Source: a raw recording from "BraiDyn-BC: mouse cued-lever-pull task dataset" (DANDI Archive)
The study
25 water-restricted, head-fixed mice learned over 15 sessions to pull a lever with the right forelimb within 1 s of a tone and hold it for water. The collection links cortex-wide activity to movement and learning; rest and sensory stimulation were also imaged.

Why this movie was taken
It is one task session of many, not chosen for its content. The awake female (VGluT1-Cre::Ai162, 138 days) has GCaMP6s in excitatory neurons, imaged wide-field through intact skull: population calcium, not single cells. Left panel: blue-excited fluorescence, fixed contrast. Right panel: blue minus violet dF/F (reduces blood-flow signals; some remain on vessels) against each pixel's 25th percentile in the clip, -4.0% black to +28.2% white. Olfactory bulbs top, visual cortex bottom, left hemisphere left. The clip covers 0-59.4 s, 199 frames, each averaging 9 raw frames (about 0.3 s), so faster changes are blurred. No spatial scale. Tones (0.2 s), each followed by a successful pull: 3.9, 13.0, 41.3, 53.1 s; water: 4.5, 13.6, 41.8, 53.6 s. Longer pulling bouts: 4.1-5.5, 8.5-9.4, 13.2-15.5, 41.5-43.3, 47.9-49.6, 53.3-55.5 s, with brief pulls between; licking accompanies some.

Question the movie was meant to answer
Does dorsal cortical activity change around tones, pulls, licking and reward, or at other times, and if so where and when?

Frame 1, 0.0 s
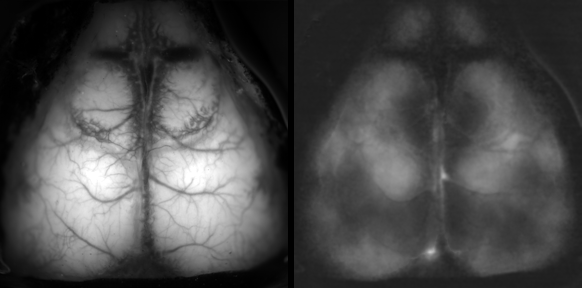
The dorsal cortex of an awake mouse is being filmed through intact skull. Excitatory neurons carry GCaMP6s, which brightens when spiking lets calcium into the cell, so each spot pools many cell bodies, dendrites and axons. Frontal motor areas lie behind the olfactory bulbs, limb, trunk and face somatosensory areas behind and lateral to them, retrosplenial cortex along the midline and visual cortex at the back. Corpus callosum axons and shared inputs normally keep the hemispheres closely matched. A right-forelimb pull should engage left sensorimotor cortex most directly, though in other mouse studies movement and licking recruit much of both hemispheres. GCaMP6s decays over a second or so, so signals outlast the spiking.

The cortex is already active, nearly 4 s before the first tone, because the mouse is already moving: the lever record shows an uncued pull from 0.0 to 0.5 s, with lick contacts from 0.1 s. Paired patches in the parietal region, probably limb and trunk somatosensory cortex, stand 12-14% above their baseline, as do anterolateral frontal, lateral and posterior visual zones more weakly. The frontal zone could include tongue and jaw motor cortex, which lies laterally in the frontal lobe [PMC6859494]. Medial frontal cortex and the territory between the somatosensory patches and visual cortex are quieter. The sharp bright spots on the midline sinus are probably residual blood-flow or movement signal.

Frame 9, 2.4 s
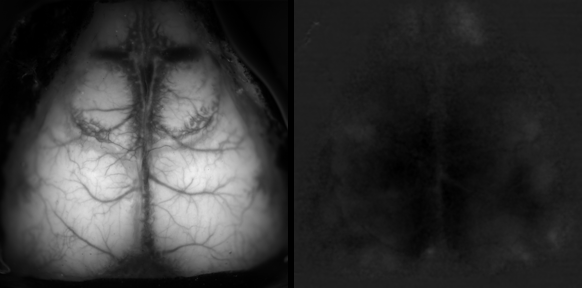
The cortex carries the opening pull's activity past the end of the movement, then falls quiet before the first tone. The paired parietal somatosensory patches stay strong to 0.9 s, while anterolateral frontal cortex weakens steadily once lever and lick contacts stop near 0.5 s. By 0.9-1.2 s activity has shifted backward and outward: lateral posterior cortex, strongest on the left and probably near posterior barrel or higher visual areas, and posterior visual cortex brighten. The olfactory bulbs also rise together, peaking near 1.2 s. This second stage starts after the recorded pull and licking, so it is not simply lever feedback; a bout of sniffing and whisking could link these regions, but neither is visible here, and a change in posture or arousal is also possible.

From 1.5 s the signal drains nearly everywhere, with visual cortex and the bulbs lagging. This pace fits GCaMP6s decay after spiking drops widely, as body movement on the load sensor falls too. By 2.4 s medial parietal and retrosplenial cortex lie slightly below baseline, reflecting low population activity, perhaps with some residual blood-flow error.

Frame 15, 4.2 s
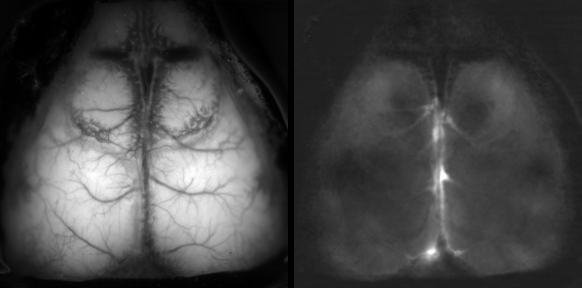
The cortex produces a brief spontaneous episode, with no recorded pull or lick, then changes state as the first trial begins. After near-silence at 2.7 s, paired medial frontal and lateral patches, probably secondary motor and barrel cortex, light up together at 3.0 s, with a smaller right visual focus. In other mouse studies these motor and whisker areas are strongly interconnected and often co-active, so a whisk is plausible but unseen. The frontal patches fade within 0.6 s, implying a short burst, while right posterior lateral and visual foci outlast them. By 3.9 s faint retrosplenial activity remains beside dark parietal patches.

At 4.2 s, just after the tone and as pulling and licking begin together (both from 4.1 s), both hemispheres rise modestly, most in anterolateral frontal cortex around a dimmer medial frontal core. There is no clear left bias, so this looks less like right-forelimb output than a bilateral drive, perhaps for tongue and jaw; in other mice licking is driven from lateral frontal cortex [PMC6859494]. Tone, pull and lick cannot be separated here. The intense midline glow follows the sinus and its tributaries, probably from brain motion or blood volume, which may also inflate the diffuse rise.

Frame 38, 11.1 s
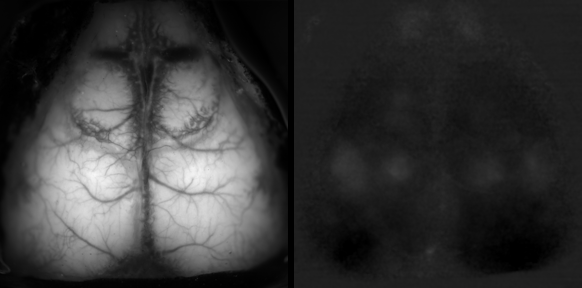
The cortex answers two pulling bouts with broad bilateral activation, one cued and rewarded, the other without a tone. By 5.4 s, as the first pull and its licking end, the limb and trunk somatosensory patches that were dark at pull onset are strong, along with anterolateral frontal and posterior visual cortex, while the medial frontal core stays dim. This lag suggests sensory feedback and whole-body movement more than the motor command. The bulbs peak near 6.3 s, perhaps from sniffing, and most cortex has faded by 6.9 s. Lateral cortex then switches on again on both sides at 7.5-8.1 s with no pull or lick recorded, probably a whisker or face episode.

Retrosplenial cortex rises at 8.4-8.7 s, as the uncued pull begins. The parietal patches follow from 8.7 s, before the first lick at 8.9 s, whereas anterolateral frontal cortex and the sinus glow strengthen only at about 9.0 s, with the licking. By 9.9 s, after the bout, somatosensory, probable barrel and frontal cortex are strongly active, so neither tone nor reward is required. The sinus glow is gone by then, favouring a neural origin for the broad activation. By 11.1 s only faint somatosensory patches remain, and visual cortex is below baseline, more extensively on the right.

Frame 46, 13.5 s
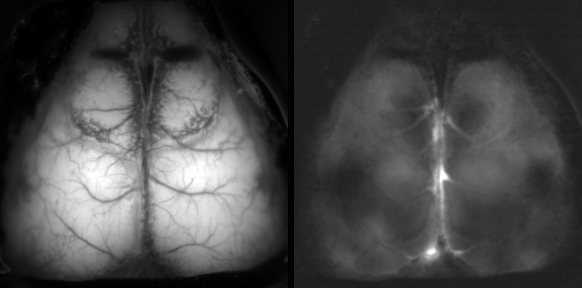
The cortex runs through a spontaneous episode between trials, with no recorded pull or lick, then enters the second cued pull from deep quiet. As the somatosensory patches fade at 11.4 s and visual cortex reaches its lowest level, retrosplenial cortex begins to rise on both sides. It peaks near 12.0 s while frontal and parietal cortex brighten modestly. A brief arousal change or unregistered small movement could drive this; retrosplenial cortex also rose as the uncued pull began, so it does not mark one specific behaviour. By 12.6 s posterior cortex is at or below baseline, and at 12.9 s, the frame that contains the tone, almost the whole dorsal cortex is at the lowest level seen so far.

The tone, pull and licking (from 13.2 s) reverse this: anterolateral frontal cortex and a faint retrosplenial signal rise first. By 13.5 s, around water delivery, parietal limb and trunk patches and posterior lateral zones join, while the medial frontal core and probable barrel cortex stay relatively dim. The first trial's frontal pattern repeats with licking again starting alongside the pull, so a bilateral tongue and jaw drive explains it at least as well as a general task drive. The sinus glow returns with the licking but was absent at 12.0 s, again favouring movement or blood volume over neural activity there.

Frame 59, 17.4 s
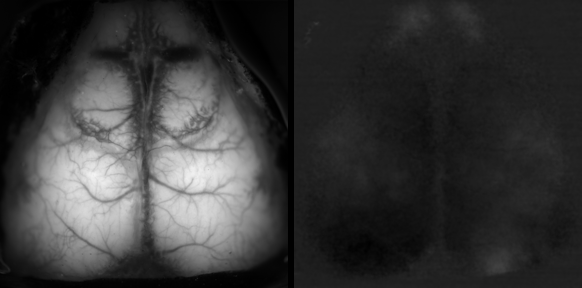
The somatosensory cortex takes over as the rewarded pull and licking continue past water delivery, then activity collapses as the bout ends. Anterolateral frontal cortex is strongest at 13.8-14.1 s, while the paired parietal limb and trunk patches keep building, the left to about 14.7 s and the right to about 15.3 s. This repeats the first trial's order and fits sensory feedback from the held lever and posture, with the load sensor showing strong body movement. At 14.7 s the left patch is somewhat brighter and extends farther forward and outward, as contralateral right-forelimb input would predict, but its core is matched on the right by 15.0 s. The sinus glow dips at 14.7 s, returns near full strength at 15.0 s and fades as licking stops at 15.5 s, so it accompanies the whole lick bout and could add to the signal until then.

After 15.5 s the patches fade within about 1.3 s, consistent with GCaMP6s decay after spiking drops. The bulbs stay up late, peak near 16.2 s and outlast most of cortex, again possibly through sniffing. By 17.4 s left visual cortex is below baseline while a small right visual focus persists, so posterior cortex is not fully matched across hemispheres.

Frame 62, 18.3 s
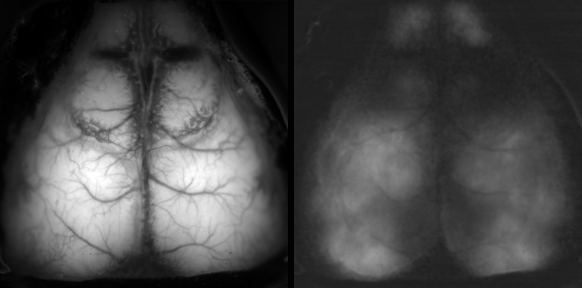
The cortex launches a new episode about 2 s after the rewarded pull ends, with a brief uncued pull at 17.8 s and no lick contact. It begins in sensory rather than frontal cortex: the paired parietal limb and trunk patches rise in the frame that contains the pull and strengthen at 18.0 s as lateral posterior cortex joins. By 18.3 s visual cortex has jumped on both sides, going on the left from below baseline to among the most active areas. The bulbs brighten too, whereas retrosplenial and anterolateral frontal cortex stay low, unlike in the cued pulls with licking, and the medial frontal core rises only faintly. The anterior, probably forelimb, part of parietal cortex reaches 13% on the left against 7% on the right, as a right-forelimb movement would predict.

Limb feedback could therefore start the episode, and the load sensor records strong body movement over 18-20 s, so posture, whisking or sniffing may recruit the rest. A spontaneous wave spreading backward is still possible. A faint sinus glow at 17.7 s is gone by 18.0 s while cortex keeps brightening, favouring neural activity there.

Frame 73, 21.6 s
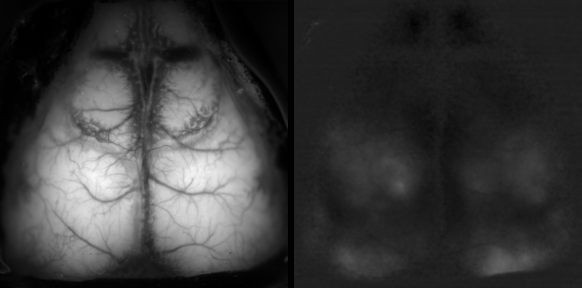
The cortex carries the uncued episode to a sensory-dominated peak, the strongest cortex-wide activity so far, then shuts most of it down within about 1.5 s. By 18.9 s the right parietal limb and trunk patch matches the left, so the earlier left bias was partly a lead. Parietal and visual cortex and the bulbs all peak near 19.2 s. Medial frontal cortex rises modestly while anterolateral frontal cortex stays near baseline, reversing the frontal pattern of cued pulls. A second brief pull is recorded at 19.1-19.3 s and the load sensor shows strong body movement, but no licking, so whole-body movement with limb feedback is the likeliest driver; whisking or sniffing may add to it but is not visible. The sinus stays dark despite this movement, so its glow is not a general sign of body motion.

From 19.8 s the signal falls at a pace fitting GCaMP6s decay as the body becomes still, and by 21.6 s the bulbs are below baseline. One small focus at the posteromedial edge of the left parietal patch, probably hindlimb or trunk cortex, stands out at 21.0 s and persists, suggesting local renewed spiking. Faint bilateral lateral activity at 21.6 s, probably in barrel cortex, may start another episode.

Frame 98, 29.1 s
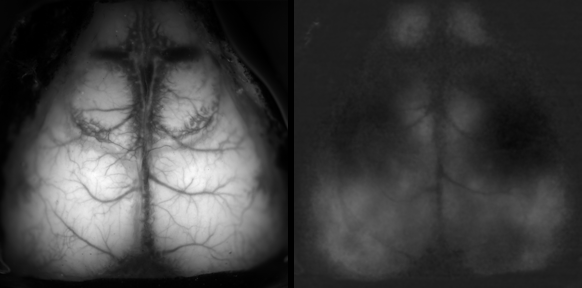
The cortex cycles through several activity states with no tone, most of them around brief self-paced pulls. The faint activity at 21.6 s precedes a broad episode that rises from 22.2 s and peaks with a pull and lick at 22.5 s: both parietal limb and trunk patches are strong, with visual cortex, bulbs and some anterolateral frontal cortex, while retrosplenial and medial frontal cortex stay low. A modest sinus glow accompanies it. Parietal cortex has drained by 24.0 s, when visual cortex brightens again on both sides.

Weaker patterns follow: medial frontal, retrosplenial and lateral activity around a pull at 24.5 s, then a diffuse rise, strongest in anterolateral frontal cortex, with a pull and lick at 26.5 s. At 27.6-27.9 s somatosensory cortex falls well below baseline while right visual cortex stays active. At 28.5 s paired anterolateral frontal foci reach 7% with no lick recorded, so that region does not need tongue contact; preparation for the 29.0 s pull or jaw movement could drive it. By 28.8-29.1 s retrosplenial, medial frontal and posterior cortex and then the bulbs rise around that pull, but lateral frontal and anterior parietal cortex remain dark, most deeply on the right. This split argues against a uniform arousal or blood-volume change and suggests separate networks.

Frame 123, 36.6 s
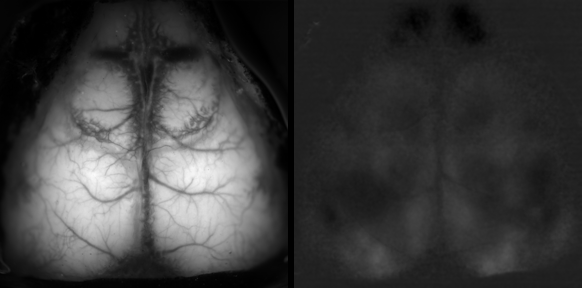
The cortex keeps switching between sensory, visual and movement-linked states with no tone. Suppression spreads across sensorimotor cortex on both sides by 30.3 s. With a brief pull at 30.8-31.1 s medial frontal cortex brightens first, at 30.9 s, and the parietal limb and trunk patches follow at 31.2 s, more strongly on the left (11% against 6%), as right-forelimb feedback would predict; by 32.4-33.0 s they are at or below baseline. At 33.0 s right visual cortex is bright and left visual cortex suppressed. Input favouring the left eye or local spontaneous activity could produce this asymmetry; a global arousal change alone would not.

At 33.3-33.6 s retrosplenial cortex surges to about 11% on both sides with medial frontal cortex, just before an uncued pull at 33.8 s, while the parietal patches are still near baseline; preparation or arousal could explain it. As pulling and licking begin, anterolateral frontal and parietal cortex become active on both sides, with a sinus glow at 33.9 s, and the medial frontal core is relatively dim by 34.2 s. This matches the cued pulls without any tone or water. Visual cortex favours the left at 34.5 s but the right by 35.4 s, when most cortex has collapsed. At 36.6 s weak visual and retrosplenial activity remains while the bulbs lie well below baseline, perhaps between bouts of sniffing.

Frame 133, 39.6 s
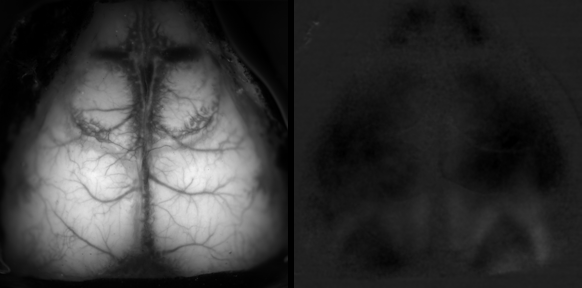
The cortex switches on a network almost opposite to the pull pattern, with no tone or movement recorded at the time. Weak parietal and left visual activity at 37.2-37.8 s spans a brief pull at 37.4 s, and lateral sensorimotor cortex dips by 38.1 s. The mouse is then close to its stillest on the load sensor. Medial frontal and retrosplenial cortex and lateral posterior cortex, probably barrel and adjoining areas, brighten by 38.7 s, while the parietal limb and trunk patches stay dark.

On the right, activity outlines a darker triangle, probably the core of primary visual cortex (V1) ringed by higher visual areas, with another active strip at V1's posterior edge; the left pattern is weaker and more diffuse. In other mouse studies, medial frontal, retrosplenial and higher visual areas are strongly interconnected. An eye movement, whisking, left-eye input or spontaneous activity could recruit them, but none can be confirmed. The dark sinus and the low load signal argue against movement artefact.

Most signal fades between 39.0 and 39.6 s, a fast but plausible GCaMP6s decay, leaving a faint right visual ring and sensorimotor cortex and the bulbs below baseline.

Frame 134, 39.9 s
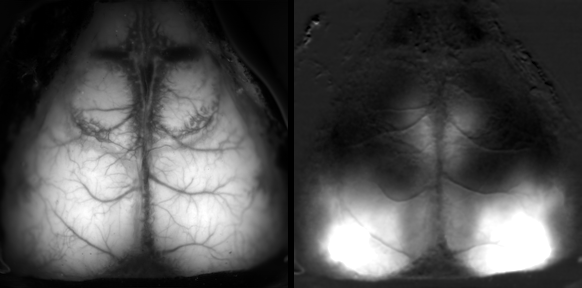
Visual cortex fires massively on both sides, 1.4 s before the next tone and with no pull or lick recorded. Within one 0.3 s frame, V1, including the core that was dark at 39.6 s, and probably surrounding higher visual areas pass the +28.2% display limit, so the true peak is hidden. The raw fluorescence brightens there too, by about a quarter, while the area outside the brain does not, so stray light on the camera is unlikely. Such speed, bilateral extent and strength suggest synchronous visual drive, perhaps a sudden light change or large eye movement, or strong internally generated activity. Similar bursts recur in this mouse's pre-training rest and day-1 recordings, so a reward task is not needed to produce them.

Medial frontal and retrosplenial cortex rise less, plausibly through their known links with visual areas, or through shared arousal. The parietal limb and trunk patches stay dark and the bulbs remain below baseline, arguing against a pull or uniform arousal. Embossed edges along the vessels and skull indicate at most a very slight image shift, and the load sensor is near its lowest, so a gross startle is unlikely; motion would not produce smooth activation confined largely to visual cortex.

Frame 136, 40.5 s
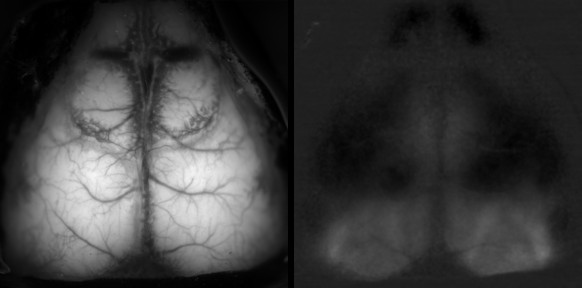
Visual cortex shuts down almost as abruptly as it fired. Its signal falls from above the display limit to roughly half of it or less by 40.2 s and to only a few percent above baseline across most of V1 by 40.5 s, so the event was a brief synchronous burst rather than sustained visual drive. This is faster than GCaMP6s usually decays after strong activity. Probably inhibition ended the spiking, while incoming blood or slight motion sharpened the apparent fall or inflated the peak; the embossed edges fade over the same interval.

The lateral margins, probably lateral higher visual areas, stay brightest, with a weaker band beside V1 on the right. This partly restores the ring seen before the burst and suggests slower or prolonged firing there. Medial frontal and retrosplenial cortex fade in parallel, consistent with shared drive. Sensorimotor cortex stays below baseline and the bulbs sink further, so 0.8 s before the tone there is no visible sign of preparation for the pull.

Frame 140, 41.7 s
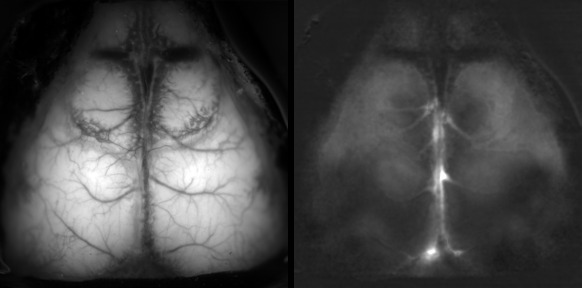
The cortex goes from a deep post-burst quiet straight into the third cued pull. V1 falls to baseline before its surround, which keeps weak bands at 40.8 s, and by 41.1 s most of the cortex is at or below baseline. V1 then sinks to the lower display limit on both sides at 41.4 s. Post-burst inhibition could silence it, but blood flowing in 1-2 s after the burst and absorbing light would look similar.

The tone at 41.3 s, with pulling and licking both from 41.5 s, brings a rapid reversal. At 41.4 s frontal cortex is barely raised; by 41.7 s anterolateral frontal cortex is active on both sides around a dim medial frontal core, with weaker parietal limb and trunk patches starting to rise. This third repeat, again without clear left bias and again as licking begins, fits a bilateral tongue and jaw drive that runs alongside the forelimb pull; tone and licking cannot be separated here. The sinus glow appears before the broad cortical rise, fitting movement or blood volume. V1's return towards baseline may partly share that artefact.

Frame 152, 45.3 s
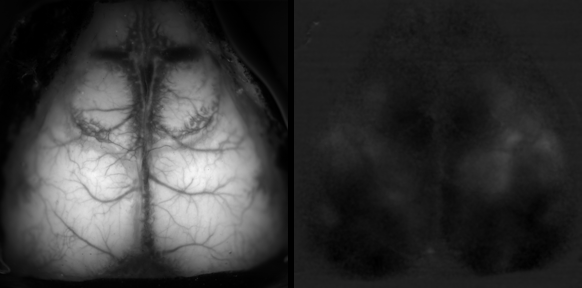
The third rewarded pull recruits frontal and somatosensory cortex strongly on both sides, then activity drains after the lever bout ends. The load sensor shows its largest body movement of the clip so far. At 42.3 s, half a second after water, anterolateral frontal cortex and the parietal limb and trunk patches are both bright around the dim medial frontal core, and both are stronger on the right, ipsilateral to the pulling limb. Frontal cortex then weakens while the parietal patches stay strong to 43.5 s, a third repeat of this order that fits sensory feedback from limb, posture and perhaps licking. The sinus glow falls by half at 42.9 s, flares again at 43.2 s and is nearly gone by 43.8 s, just after licking stops; the parietal patches are still bright then, so their late signal is unlikely to be artefact.

The right bias means the left bias of the second pull is not a consistent forelimb signature; left-limb bracing or trunk posture could contribute. The bulbs peak late again, near 44.1 s, perhaps with sniffing. By 45.3 s medial frontal and visual cortex lie below baseline, with only weak, mainly right somatosensory activity remaining. Visual cortex never joined strongly, unlike in the first pull.

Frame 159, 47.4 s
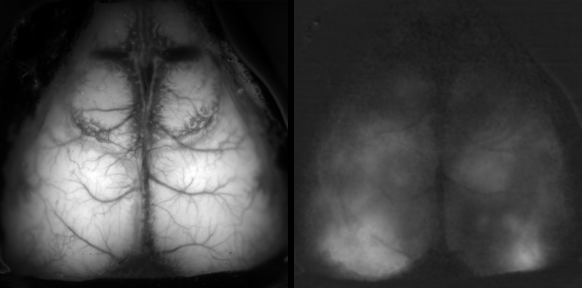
The cortex runs two uncued episodes in sequence, one with a brief pull and probably facial, the next visual. From 45.6 to 46.2 s, alongside a recorded pull at 45.5-45.8 s without licking, probable barrel cortex, the parietal limb patches (stronger on the right) and anterolateral frontal cortex rise around the dim medial frontal core. The right, ipsilateral limb bias argues against lever feedback as the only source. The bulbs rise weakly by 46.2 s, close to barrel cortex rather than well after it as after the cued pulls. That timing would fit coupled sniffing and whisking, though neither is visible, and the sinus stays dark.

As this fades by 46.8 s, left visual cortex switches on and becomes broadly active by 47.1 s. Right visual cortex responds mainly in a lateral focus, perhaps binocular V1 or a lateral higher visual area, while its medial part stays dark. This reverses the right-favouring asymmetry seen near 33 s. Right-eye input, a gaze shift or local spontaneous firing could explain it; uniform arousal could not.

By 47.4 s somatosensory cortex rises again on both sides, more extensively on the left, up to 0.5 s before the listed uncued pull. Preparation, an unlisted small movement or coincidence are all possible.

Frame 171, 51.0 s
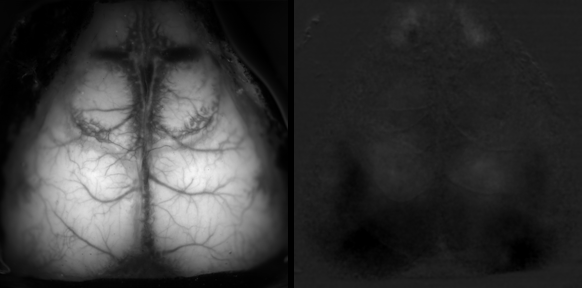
The cortex is already broadly active as the uncued pull begins. By 48.0 s, within about 0.1 s of listed onset, both parietal limb patches, lateral cortex, visual cortex and the bulbs are bright, and parietal cortex had reached about 12% in the frame before. The rise therefore preceded the bout, favouring preparation or an unlisted body movement over lever feedback alone. This is the one long pull without lick contacts, and its probable forelimb cortex stays clearly left-dominant, averaging 13% against 7% on the right, as right-forelimb use predicts; the hemispheres match only by about 50.4 s, after release.

During the pull, lateral cortex fades and the limb patches dip at 48.9 s, then strengthen again at 49.5 s, perhaps with renewed limb movement or release. Anterolateral frontal cortex stays near baseline, dimmer than medial frontal cortex, unlike in the cued pulls, and the sinus barely glows. The frontal crescent is therefore not required for pulling, and licking is the likelier link, although one bout cannot prove it. The bulbs are active from onset, so they do not always peak late, and rise again from 49.8 s alongside a left-biased visual burst, perhaps from sniffing and a gaze shift.

Most activity then drains. By 51.0 s visual cortex is well below baseline on both sides, through post-activity inhibition or incoming blood.

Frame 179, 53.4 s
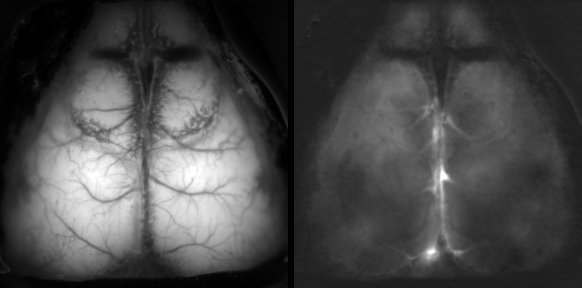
The cortex passes through a weak, probably sniff- or whisk-related episode into focal sensory suppression, then enters the fourth cued pull from the frontal side. By 51.9 s the bulbs, lateral cortex and a pair of small foci, probably higher visual areas, are active while the left parietal limb patch darkens. That hole deepens by 52.5 s, with only a weaker right counterpart. Reduced limb input during stillness, or local inhibition, could explain it; a local blood-flow error is also possible.

At 52.8 s, before the 53.1 s tone, frontal cortex lights up on both sides, more on the left and including the medial frontal core, with lateral cortex and sinus glow still absent. Because it comes first, this rise cannot be a response to the tone; anticipation, self-generated preparation or coincidence could explain it. It persists through the tone, as licking begins at 53.2 s and the pull at 53.3 s. By 53.4 s activity spreads outward and backward, farther on the left as right-forelimb use predicts, around a relatively dim core. The sinus now glows, so movement or blood volume may inflate the spread. Here frontal activity precedes the glow, unlike the third pull.

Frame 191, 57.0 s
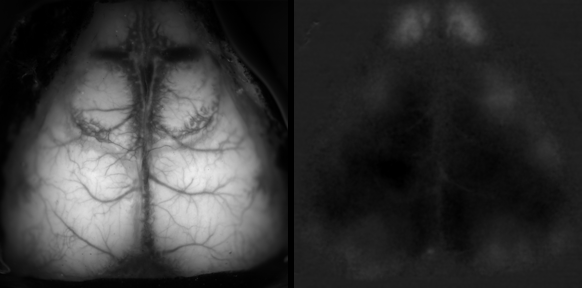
The fourth rewarded pull recruits cortex in much the same order as the earlier cued pulls, then activity falls into a brief quiet. By 54.0 s, after water and during licking, anterolateral frontal, parietal limb and trunk and posterior visual cortex are active on both sides, while the medial frontal core and probable barrel cortex stay dim. Frontal and visual activity then weaken, but the parietal patches hold to 55.8 s, just past the bout's end and after the sinus glow has faded with the last licks at 55.4 s. That supports sustained somatosensory feedback, again nearly matched across hemispheres.

The bulbs peak near 56.1 s, a late rise perhaps from sniffing, as the patches collapse by 56.4 s. By 57.0 s most sensorimotor and retrosplenial cortex is below baseline, sparing weak, mainly right anterolateral and lateral foci. The quiet is regional rather than the deepest of the session: before the second tone almost the whole cortex was lower. The left parietal patch is darkest, as at 52.5 s; both dips follow activity there, so post-activity inhibition, incoming blood or reduced limb input could explain them.

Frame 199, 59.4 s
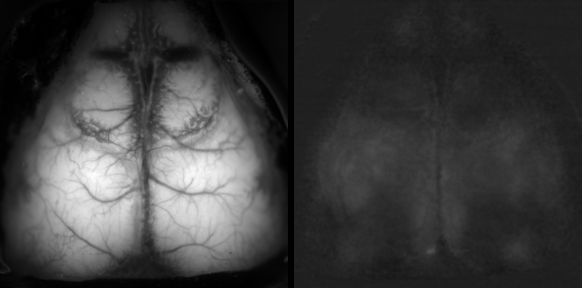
The cortex recovers quickly from its post-pull quiet and runs a weak uncued sequence through somatosensory, visual and retrosplenial areas. A brief pull is recorded at 57.2-57.5 s, and the deep suppression lifts with it; by 57.6-57.9 s the paired parietal limb and trunk patches are active with posterior visual cortex and the bulbs, while probable barrel cortex beside them stays dark, most clearly on the left. Limb input from that pull without much whisker input would fit, although the patch is slightly stronger on the right, which suggests posture contributes. No licking is recorded, anterolateral frontal cortex stays low and the sinus does not glow.

The patches fade from 58.2 s, the right more slowly, and visual cortex drops well below baseline by 58.8 s. At 59.1 s, the frame containing another brief pull at 59.2 s, retrosplenial cortex rises on both sides of a dark sinus, favouring neural activity, while the bulbs reach baseline, perhaps as sniffing wanes. By 59.4 s lateral sensorimotor cortex joins weakly, somewhat more on the left, as feedback from that pull would predict. Arousal or the start of another spontaneous episode could also produce this diffuse rise; the clip ends before showing which.

